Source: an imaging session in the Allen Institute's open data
# A few somatostatin cells answer slow and fast motion but skip the middle

A visual neuron is expected to have one favourite speed. In this patch of mouse primary visual cortex, eight of 123 somatostatin (Sst) interneurons had two. They responded well to stripes passing once per second, weakly to stripes passing four times per second, and well again at fifteen. The fast response arrived later than the slow one, kept growing for as long as the stimulus lasted, and generally favoured different directions. Other Sst cells showed the same lag and change of tuning, so what set the eight apart was the dip between two strong responses.

Their neighbours were just as far from uniform. Most deep cells were driven by strong gratings and were selective for direction. Most shallow cells did not respond. A handful were far busier on a blank screen than during strong gratings. All of this comes from one hour in one mouse, and the mechanisms offered below are interpretations that the recording did not test.

## The cells and the experiment

Other work has established the outline of the circuit. Sst cells collect excitation from nearby pyramidal neurons and return inhibition, largely to their dendrites. The excitatory synapses onto Sst cells start weak and strengthen during a train of spikes, so they favour sustained activity (Pala and Petersen, 2015, Neuron, in touch cortex). Sst cells and another class of interneuron, the VIP cells, inhibit each other. VIP cells prefer faint gratings and Sst cells strong ones (Millman and colleagues, 2020, eLife).

Here a female mouse, nearly four months old, watched a screen with her head fixed, free to run on a disc. She had no task, so the session says nothing about learning. Her Sst cells carried the calcium indicator GCaMP6f. Eight stacked planes, each 400 µm across, were imaged about 9.5 times per second at nominal depths of 58 to 290 µm, mostly layer 2/3. The top planes held many cell bodies, so they probably lay deeper than labelled. There were 123 cells, counting only once those that appeared in more than one plane.

Gratings drifted in eight directions for two seconds each, with one second of grey between them. One block varied contrast from 5% to 80% at a drift rate of 1 Hz, meaning one stripe cycle per second. The next varied the rate from 1 to 15 Hz, or 25 to 375 degrees per second, at 80% contrast. Stripe width never changed, so speed and flicker rate rose together. After six minutes of grey screen both blocks ran again, for 1,120 trials in all, 32 of them blank.

Strong gratings excited 67 of the 123 cells (54%) beyond the glow of the surrounding Sst fibres. These are called the driven cells below. As expected, they needed high contrast. The median cell gave 10% of its full response at 20% contrast, and 40% of it at 40% contrast.

## Some cells have two preferred speeds

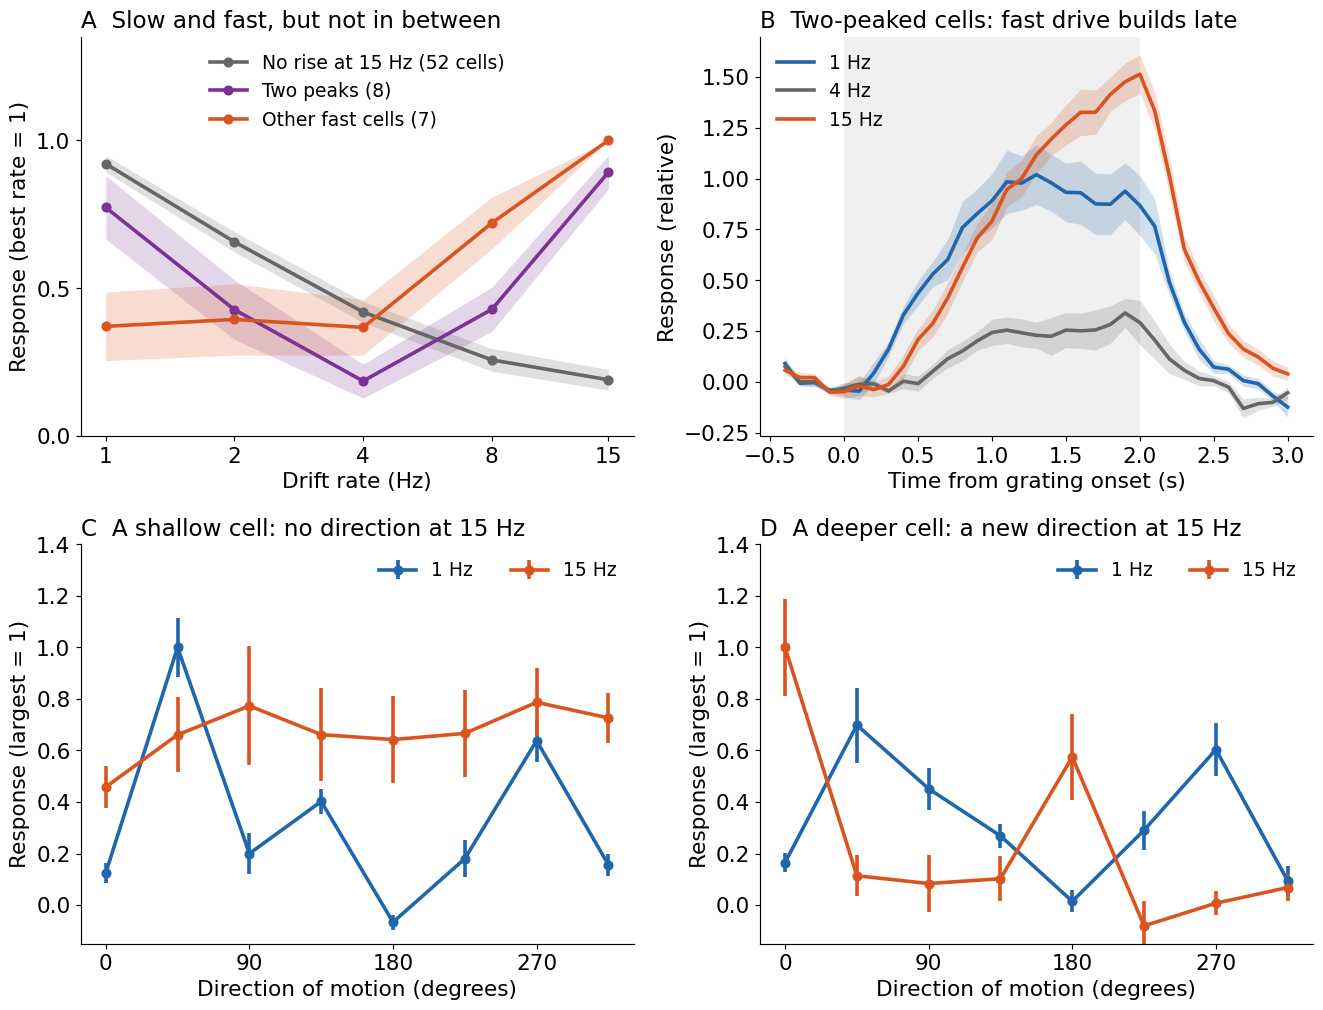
Most driven cells liked slow motion. Fifty of the 67 responded best at 1 or 2 Hz, only two at 4 Hz, and 15 at 8 or 15 Hz. The summed response fell from its peak at 1 Hz to 41% at 4 Hz and 32% at 8 Hz, then recovered to 43% at 15 Hz.

The recovery came mainly from a minority of fast cells. Fifteen cells (22%) responded reliably more at 15 Hz than at 4 Hz. Eight of those also responded reliably more at 1 Hz than at 4 Hz, which gave them two peaks (panel A; bands and bars are standard errors). Their response at 4 Hz was typically a fifth of their best.

The dip was repeatable. Cells picked for two peaks in the first drift-rate block showed the dip again half an hour later in nine cases of nine, and picking in the reverse order gave seven of nine. Seven of the eight kept both peaks when the mouse was still. The surrounding fibres showed a shallow dip too, but at 15 Hz the fast cell bodies brightened about six times as much as their surroundings. Three of the eight cells were visible in a second plane and showed both peaks there, which argues against an accidental overlap of two neurons.

Both peaks lie at the ends of the tested range, so the true preferred speeds may be further apart still. These cells may sum a slow-preferring and a fast-preferring group of excitatory neurons. A broad input with inhibition strongest near 4 Hz could also carve the dip.

## Fast motion acts late and changes direction tuning

In the two-peaked cells, the response to 1 Hz reached half height in 0.57 seconds, peaked at about 1.3 seconds and then sagged slightly. The response to 15 Hz took 0.93 seconds to reach half height and was the slower one in all eight cells. It grew by another 61% between the middle and the end of the stimulus, and was still climbing when the grating vanished (panel B). The indicator alone is unlikely to explain this. The same cells levelled off at 1 Hz, and the signal of the driven cells halved within about a quarter of a second after a slow grating ended.

Direction preference changed with speed in two ways. The three shallowest fast cells, all at 77 µm, responded to every direction at 15 Hz with no detectable preference. Two of them were clearly selective at 1 Hz (panel C). The trio may be responding to flicker, since the screen drew each 15 Hz cycle in only four frames.

The twelve deeper fast cells were selective at both speeds, but mostly for different directions (panel D). Their direction tuning repeated well between blocks, with median correlations of 0.77 at 1 Hz and 0.76 at 15 Hz. Between the two speeds the correlation was only 0.10.

Neither change was special to the fast cells. In the other driven cells, the weak average response to 15 Hz was just as late, reaching half height in 0.97 seconds against 0.54 at 1 Hz. Those with a direction preference at 15 Hz had also changed it (correlation 0.05). In both groups, timing and tuning shifted step by step from 1 to 8 Hz, with no sudden switch.

The lag and the new tuning therefore do not show that two-peaked cells have an extra input. More probably, the excitation reaching the whole patch changes gradually with speed, and the fast cells respond more strongly to its fast end. The slow climb would suit synapses that strengthen under sustained firing.

## The cells are selective, and neglect one direction

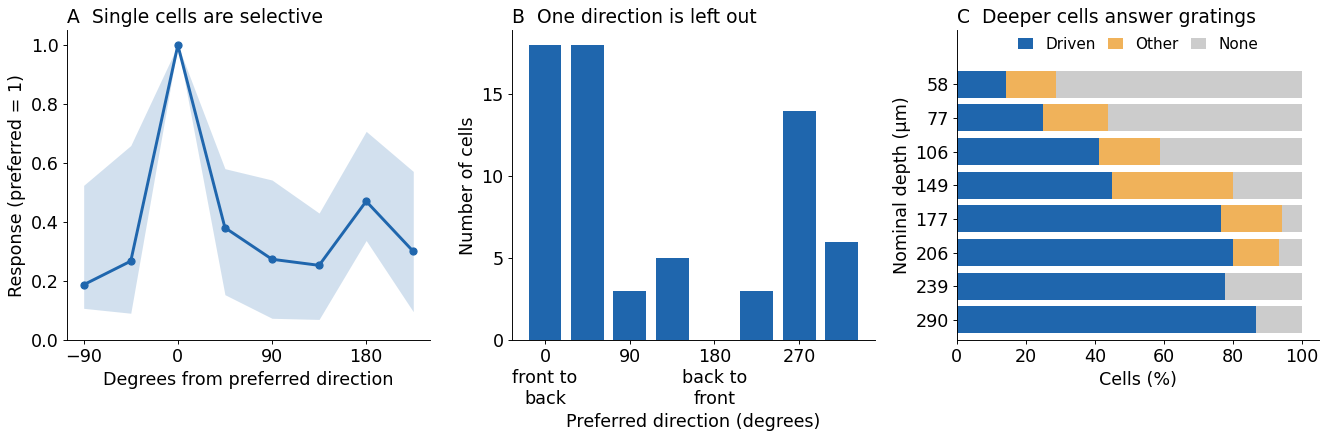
At 1 Hz, 60 of the 67 driven cells distinguished between directions. With the preferred direction chosen in one half of the session and measured in the other, the median cell gave about a quarter as much to gratings at right angles, and 47% as much to the opposite direction (panel A; the band covers the middle half of cells). A more lenient allowance for background glow raises the quarter to a third. The whole population identified which of eight directions had been shown on 74% to 91% of trials from the other half of the session, where chance is 12.5%.

Preferences were lopsided. Thirty-six cells preferred front-to-back motion (0 degrees, by the Allen Institute's convention) or one diagonal next to it. Fourteen preferred one vertical direction, and none preferred back-to-front motion (panel B). Sixty-two of the 67 responded more to front-to-back than to back-to-front, and the summed response was 3.4 times larger. It was still 3.0 times larger when the mouse was motionless. This imbalance was small at 4 Hz and gone at 15 Hz. Fast gratings brought a different one: at 8 and 15 Hz, horizontal and vertical motion drew about twice the summed response of diagonal motion.

Millman and colleagues, using matching 1 Hz gratings, found weak selectivity and varied direction preferences among Sst cells at 275 µm. Depth does not obviously explain the difference, because the cells at 290 µm here were as selective and about as biased as the rest. That study saw a front-to-back bias in VIP cells and layer 2/3 pyramidal cells, but at low contrast, so the source of this high-contrast bias is open. The selectivity suggests that Sst cells do not pool their pyramidal partners evenly, although calcium signals exaggerate differences between strong and weak firing. Slow gratings can also pull the eyes along more in one direction than another, and eye movements were not available.

## Shallow cells mostly ignore the gratings

The share of driven cells rose steeply with depth (panel C above). It was 6 of 30 (20%) in the top two planes, 16 of 37 (43%) in the next two, and 45 of 56 (80%) from 177 µm down. Across all planes, 20 further cells were suppressed, tuned to fainter gratings or only weakly affected. The remaining 36 (29%) showed no clear response, though the line between weak and none is blurred. Nineteen of those lay in the top two planes.

Poor visibility is an unlikely cause. The shallow cells were at least as bright as the deep ones and no noisier. Dim, silent cells are easier to miss at depth, but among bright cells alone, 2 of 16 shallow cells were driven, against 23 of 28 deep ones. About half of the unresponsive cells produced at least one large calcium transient during the hour, so those at least could signal.

The Sst fibres around the shallow cells did respond, as strongly as the fibres deeper down. Their glow can make a silent cell look responsive, and with only a light allowance for it, 23 of the 30 shallow cells would pass as driven. But the median shallow cell body brightened no more than its surroundings, whereas the median deep one brightened 2.8 times as much.

The upper cortex therefore seems to receive Sst inhibition during gratings while most of its own Sst cells contribute little. Ascending axons from deeper Sst cells are the likely source. The shallow cells may be a different subtype, or may need stimuli that were not shown, such as finer patterns or natural scenes.

## A few cells wake when the screen goes grey

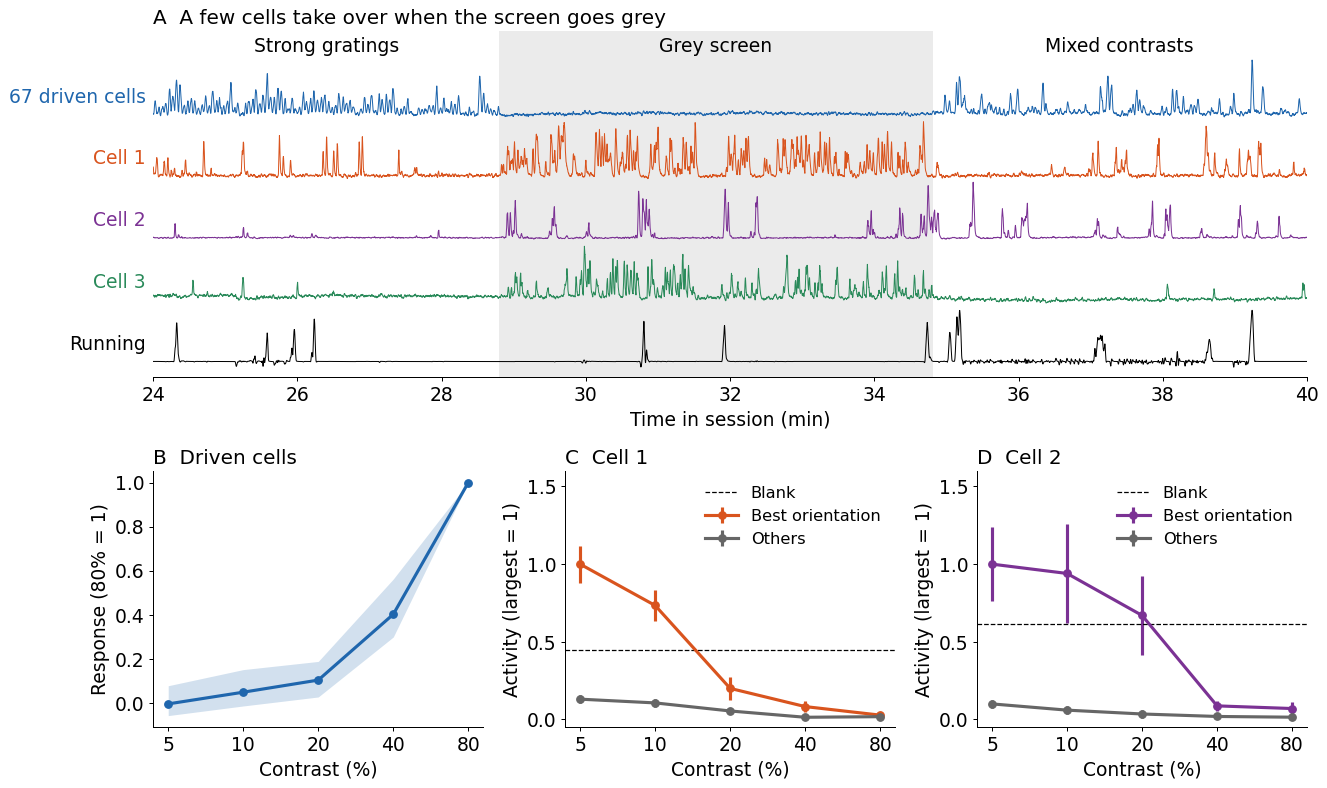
When the screen went grey for six minutes, the driven cells fell quiet. Their average rate of large transients dropped from 1.8 per minute during strong gratings to 0.02, and 62 of the 67 produced none. Seven other cells did the reverse, producing more than one transient per minute and over three times their rate during strong gratings. The most extreme, cell 3 in panel A, went from 0.3 to 11.6 per minute.

Two of the seven had a contrast curve opposite to that of the driven cells (panels B to D). Each was most active for gratings of one orientation at 5% to 10% contrast. At 80% contrast the same orientation left only 3% and 7% of that activity. The pattern held in both halves of the session and with the mouse still. Faint gratings of other orientations held both cells well below their level on blank trials. These cells thus registered contrasts to which the typical driven cell barely responded.

The best faint grating raised cell 1 to about twice its blank level. In cell 2 the rise was less reliable, so its tuning may consist largely of suppression that spares one orientation.

Suppression by strong gratings is known as a trait of VIP cells. These cells might likewise be inhibited by the driven Sst majority and released when it stops. Their identity is unconfirmed, however. This mouse line also labels some fast-spiking interneurons, about 3% of labelled cells in layer 2/3 of visual cortex (Hu and colleagues, 2013, Frontiers in Neural Circuits), and a group this small could contain such strays.

## Running multiplies the visual response

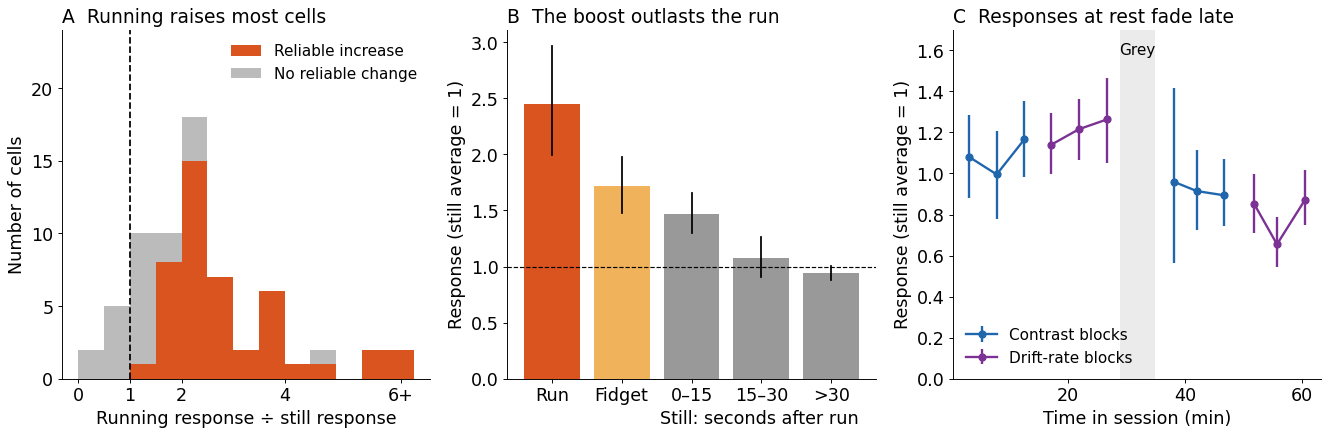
The mouse ran for only 4% of the session, in 31 bouts that typically lasted five seconds. On the 35 running trials with 40% or 80% contrast, the driven cells responded 2.4 times as strongly as they did to the same gratings at rest (95% interval 2.1 to 2.8). Sliding the running record to wrong times typically gave between 0.9 and 1.5.

Running reliably enhanced 45 of the 67 cells and reliably reduced none. The middle half of cells gained between 1.5 and 3.0 times (panel A), with no trend across depth. The unresponsive cells gained nothing on average, which argues against an artefact of brain movement.

Running did little without a grating. Four bouts on a grey screen raised the driven cells by only 1% to 11% of their response to a strong, slow grating. Two of the grey-screen cells were exceptions. They burst during all three runs in the long grey period, though not during the run that opened the session.

The boost did not need actual travel. Responses were 1.7 times the resting level when the mouse merely rocked the disc. They were 1.5 times that level in the 15 seconds after a run, with the disc still, and were back near normal by 15 to 30 seconds (panel B; bars are 95% intervals). They were also raised in the six seconds before a run, although that rests on 16 trials.

This timing points to arousal, which begins before a run and outlasts it. Earlier studies found that running enhances Sst cells during vision but not in darkness (Pakan and colleagues, 2016, eLife; Dipoppa and colleagues, 2018, Neuron). In the second study, however, a grey screen was enough for running to excite most Sst cells, an effect that was slight in the four bouts here. During gratings, stronger excitation from pyramidal cells probably outweighs any added inhibition from VIP cells.

## Little fatigue over seconds, a loss over the hour

Over seconds the driven cell bodies hardly adapted. At the end of a slow grating, the median cell kept 91% of its mid-stimulus response. Repeating the previous trial's direction lowered the response by 8%, which was within chance. The surrounding fibres, however, lost about 40% between the middle and the end of a slow grating, so Sst output may fade more than the cell bodies suggest.

Over the hour the responses did weaken. With the mouse still, they were 35% smaller in the last block than in the matching block 34 minutes earlier, and 59 of the 67 cells declined. The loss between the two contrast blocks was smaller, about 15%. Responses held or rose through the first 29 minutes, were already lower after the grey interval, and slipped further in the final block (panel C).

Bleaching is an unlikely main cause, since the resting brightness of the median cell fell by under 3%. A shift of focus may contribute, because cells that dimmed by more than 5% lost nearly half their response. Yet cells that did not dim still lost about a fifth. Responses during running went from 2.4 to 2.2 times the resting average, but on 7 and 13 trials, too few to rule out a loss as large as that at rest. Without a pupil measurement, drowsiness and habituation both remain possible.

## What this suggests about the circuit

In this mouse, different Sst cells were active under different conditions. Slow, strong motion recruited a large, mostly deep group whose members each favoured particular directions, and whose responses more than doubled during running. Very fast motion recruited a smaller, overlapping group, late and with different preferences. A blank screen left a few other cells active on their own.

Molecular subtypes of cortical interneurons are known to differ in how they follow brain state (Bugeon and colleagues, 2022, Nature). Whether the fast, silent and grey-screen cells seen here are such subtypes, or one type with different wiring, is open. Reading out the genes of the same cells would help to decide. Showing flicker without motion would test what drives the fast response.

